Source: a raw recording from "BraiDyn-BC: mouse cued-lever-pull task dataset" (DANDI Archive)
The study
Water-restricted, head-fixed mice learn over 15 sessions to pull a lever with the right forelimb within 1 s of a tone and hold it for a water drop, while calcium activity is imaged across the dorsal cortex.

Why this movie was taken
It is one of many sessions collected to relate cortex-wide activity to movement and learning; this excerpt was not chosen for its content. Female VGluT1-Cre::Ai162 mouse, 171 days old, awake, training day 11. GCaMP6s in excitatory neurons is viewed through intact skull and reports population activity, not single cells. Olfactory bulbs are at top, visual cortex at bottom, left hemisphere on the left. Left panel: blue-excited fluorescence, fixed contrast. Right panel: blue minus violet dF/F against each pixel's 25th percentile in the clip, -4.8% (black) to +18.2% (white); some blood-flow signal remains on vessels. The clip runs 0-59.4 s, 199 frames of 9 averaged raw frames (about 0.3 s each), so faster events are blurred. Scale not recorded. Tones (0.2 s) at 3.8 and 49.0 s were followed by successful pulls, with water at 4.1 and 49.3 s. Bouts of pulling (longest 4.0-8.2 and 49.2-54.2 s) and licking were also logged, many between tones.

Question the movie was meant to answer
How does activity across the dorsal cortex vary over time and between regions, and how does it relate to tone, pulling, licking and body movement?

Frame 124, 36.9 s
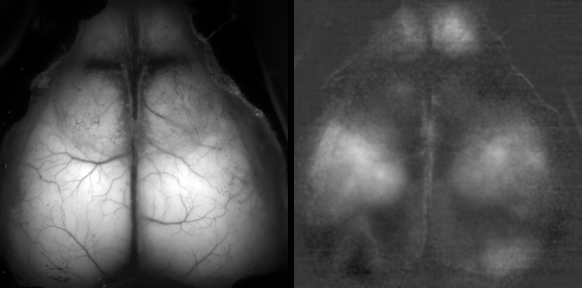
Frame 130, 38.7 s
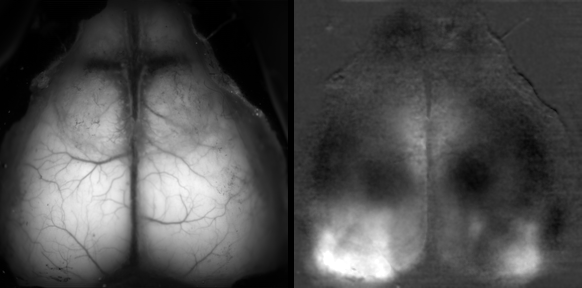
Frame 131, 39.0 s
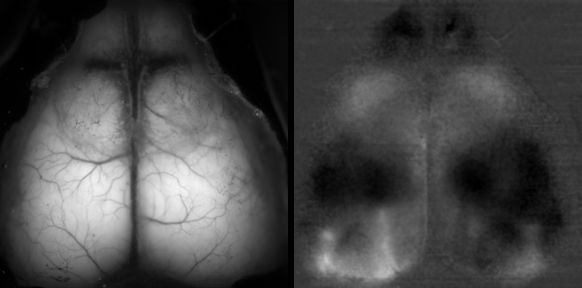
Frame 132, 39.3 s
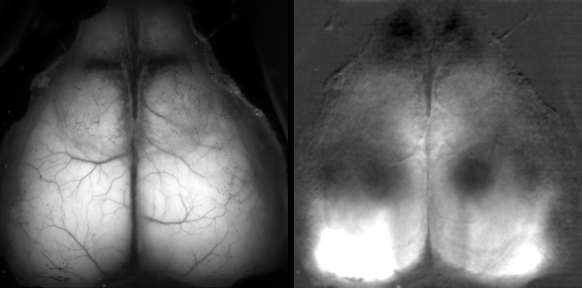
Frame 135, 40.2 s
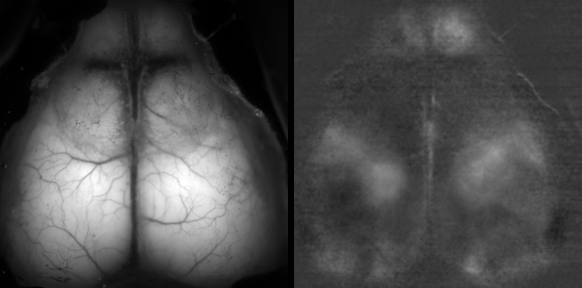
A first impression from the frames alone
Visual cortex fires, stops and refires within 0.6 s, and frontal patches appear only in the gap. Seen: left visual cortex is at the display limit at 38.7 s. At 39.0 s V1 has emptied, leaving strips along its medial and lateral edges, and at 39.3 s it is saturated again. The paired anterolateral frontal patches stand out only in the 39.0 s gap. Earlier notes measured about 14-15% to 4% to 20% in left V1, present without blood-flow correction and far too large for the brain shift. Known: GCaMP6s decays slowly, so a fall this fast means firing nearly stopped and then restarted. Inference: this could be two saccades, a blink (closing then reopening), or two bursts of an internal thalamocortical event with visual and frontal cortex alternating. Some densely expressing GCaMP6 transgenic mice show abnormal synchronous cortical events, so a non-physiological burst should also be excluded.

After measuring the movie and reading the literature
Paired surges in one mouse's visual cortex
In a mouse imaged in darkness, activity across the visual cortex rose, fell most of the way back and rose again within about 0.6 s; the signal is real and such pairs occur in all three one-minute clips of this mouse (8 pairs) but in none of three clips from other mice, their cause is untested, and the frontal patches said to mark the gap usually occur without one.

First, what could not be tested. The raw 30 Hz frames, eye video and field potentials are not available here, so the cause is open and 'firing nearly stopped and restarted' remains inference from 0.3 s averages.

What is seen: the left V1 core goes 1.2, 11.2, 2.3, at least 17, then 11.4% over frames 129-133, with the same swing in uncorrected blue. Brain shift is under a quarter pixel; light outside the cortex does not alternate with V1, though it rises about 3% with the second surge. Violet, reconstructed by subtraction, barely moves during the surge and gap and then sags by about 4.5%, as blood flow does after firing. Excerpting cannot make this. Averaging could distort its timing, and aliasing of a 5 Hz rhythm would give 0.6 s spacing, but only 3 of 8 pairs have it.

The first reading needs narrowing. Only the core empties; V1's edges hold 7-8%, and the right core barely joins the first surge. The frontal patches persist at 4.4% into the second surge and are masked by rising surroundings. Over 8 gaps in this mouse, patches stand out more than at both peaks in 6, a point in the reader's favour, but only 4 show a clear patch, and only 4 of 18 patch episodes contain a gap. Patches do not anticipate 47 pulls.

The fall is the fastest of 7 in this clip, yet matched by the fastest in the other two clips of the mouse (46% kept, against 44 and 47%). Measured from the pre-surge level it looks much faster (17%), so the answer depends on the floor.

Pairs recur in 3 of 3 clips of this mouse (2, 5, 1) and 0 of 3 clips of other mice, also with scaled thresholds and re-placed boxes. That is one mouse and six minutes in all.

Imaging was in darkness, so an outside visual cause is unlikely. I favour an internally generated visual-retrosplenial surge, at only 45%. Against it, the surges are large and narrow, the signature of aberrant events in GCaMP mice (PMC5604087), day 3 rise sizes do not rule out a separate class, and somatosensory cortex rises too in two clips. For it, known events are mostly anterolateral, and the authors report none. Saccades can drive V1 without the retina, but at about 3 per minute, against 7-21 surges here. No passage read in the source paper reports the event. Nearest known is PMC5604087; a visual-dominant paired form is all that might be new.

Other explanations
1. ABERRANT GCAMP EVENT (25%). For: over 10% dF/F, mostly bilateral, spacing near 0.5-1 s and rates near those in PMC5604087; surges in this mouse form large, narrow events (mostly 0.5-0.7 s) while V1 events in two of three other mice are mostly 1-4 s wide and the third has a few narrow ones. On day 3 the rises are broad with a thin stretch at 8-12%, so a separate cluster is not excluded. Against: known events are mostly anterolateral and usually smaller in visual cortex; amplitudes here are graded; the first surge is partly one-sided; the authors report no such events. Needed: field potential in V1. Not possible here.

2. SACCADES OR EYELIDS (20%). For: V1 responds to saccades with the retina silenced (PMC9534749); first surge lopsided. Against: about 3 saccades per minute there, 7-21 surges per minute here, in different conditions. Needed: eye video. Not available here.

3. ALIASING OR AVERAGING OF A FASTER RHYTHM (about 5%). A 5 Hz rhythm sampled at 3.33 Hz alternates frame to frame, giving 0.6 s spacing. Against: only 3 of 8 pairs have that spacing, and averaging alone would leave about 0.2 of a 5 Hz swing (my arithmetic).

4. ILLUMINATION, MOTION, BLOOD FLOW (under 3%). Against: checks.

5. FRONTAL PATCHES PREPARE THE PULL. Not supported: 47 pulls, no rise before the pull; p 0.08, 0.56, 1.0 by clip.

6. V1 SURGES PRECEDE PULLS. One of three clips (p 0.38, 0.45, below 0.001). Second test: p 0.84, 0.11, 0.03. Unresolved.

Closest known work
NEAREST: PMC5604087 (opened), aberrant events in GCaMP6 mice. Same: over 10% dF/F, brief, bilateral, 0.1-0.5 Hz, 0.5-1 s spacing. Differs: mainly anterolateral, usually smaller in visual cortex. What is left as new: a visual-dominant paired form in a VGluT1-Cre::Ai162 mouse, if it is the same phenomenon.

PMC12894671 (opened): spontaneous 5 Hz bouts in V1; visually evoked bouts shared with retrosplenial cortex; voltage imaging, lit screen. Same areas, much faster rhythm.

PMC9534749 (opened): saccade responses in V1 without retinal input; electrophysiology, far lower rate.

PMC10506534 (opened): saccade-responsive cells in visual cortex, including TIGRE 2.0 (Ai148 or Ai162) lines; two-photon, lit screen.

PMC8186564 (search result only): visual then motor activation during a visual task.

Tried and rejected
Frontal patches exclusive to the gap: rejected (4 of 18 patch episodes contain a gap), though patches stand out more in the gap than at both peaks in 6 of 8. Pull preparation: not supported. Surges precede pulls: 1 of 3 clips. Somatosensory sparing as a general feature: my first report claimed it; holds on average only in the main clip. 'Rise sizes show no separate cluster': withdrawn, day 3 is ambiguous. Fixed 0.6 s rhythm: 3 of 8 pairs. Decay too fast for GCaMP6s: not shown; depends on the floor.

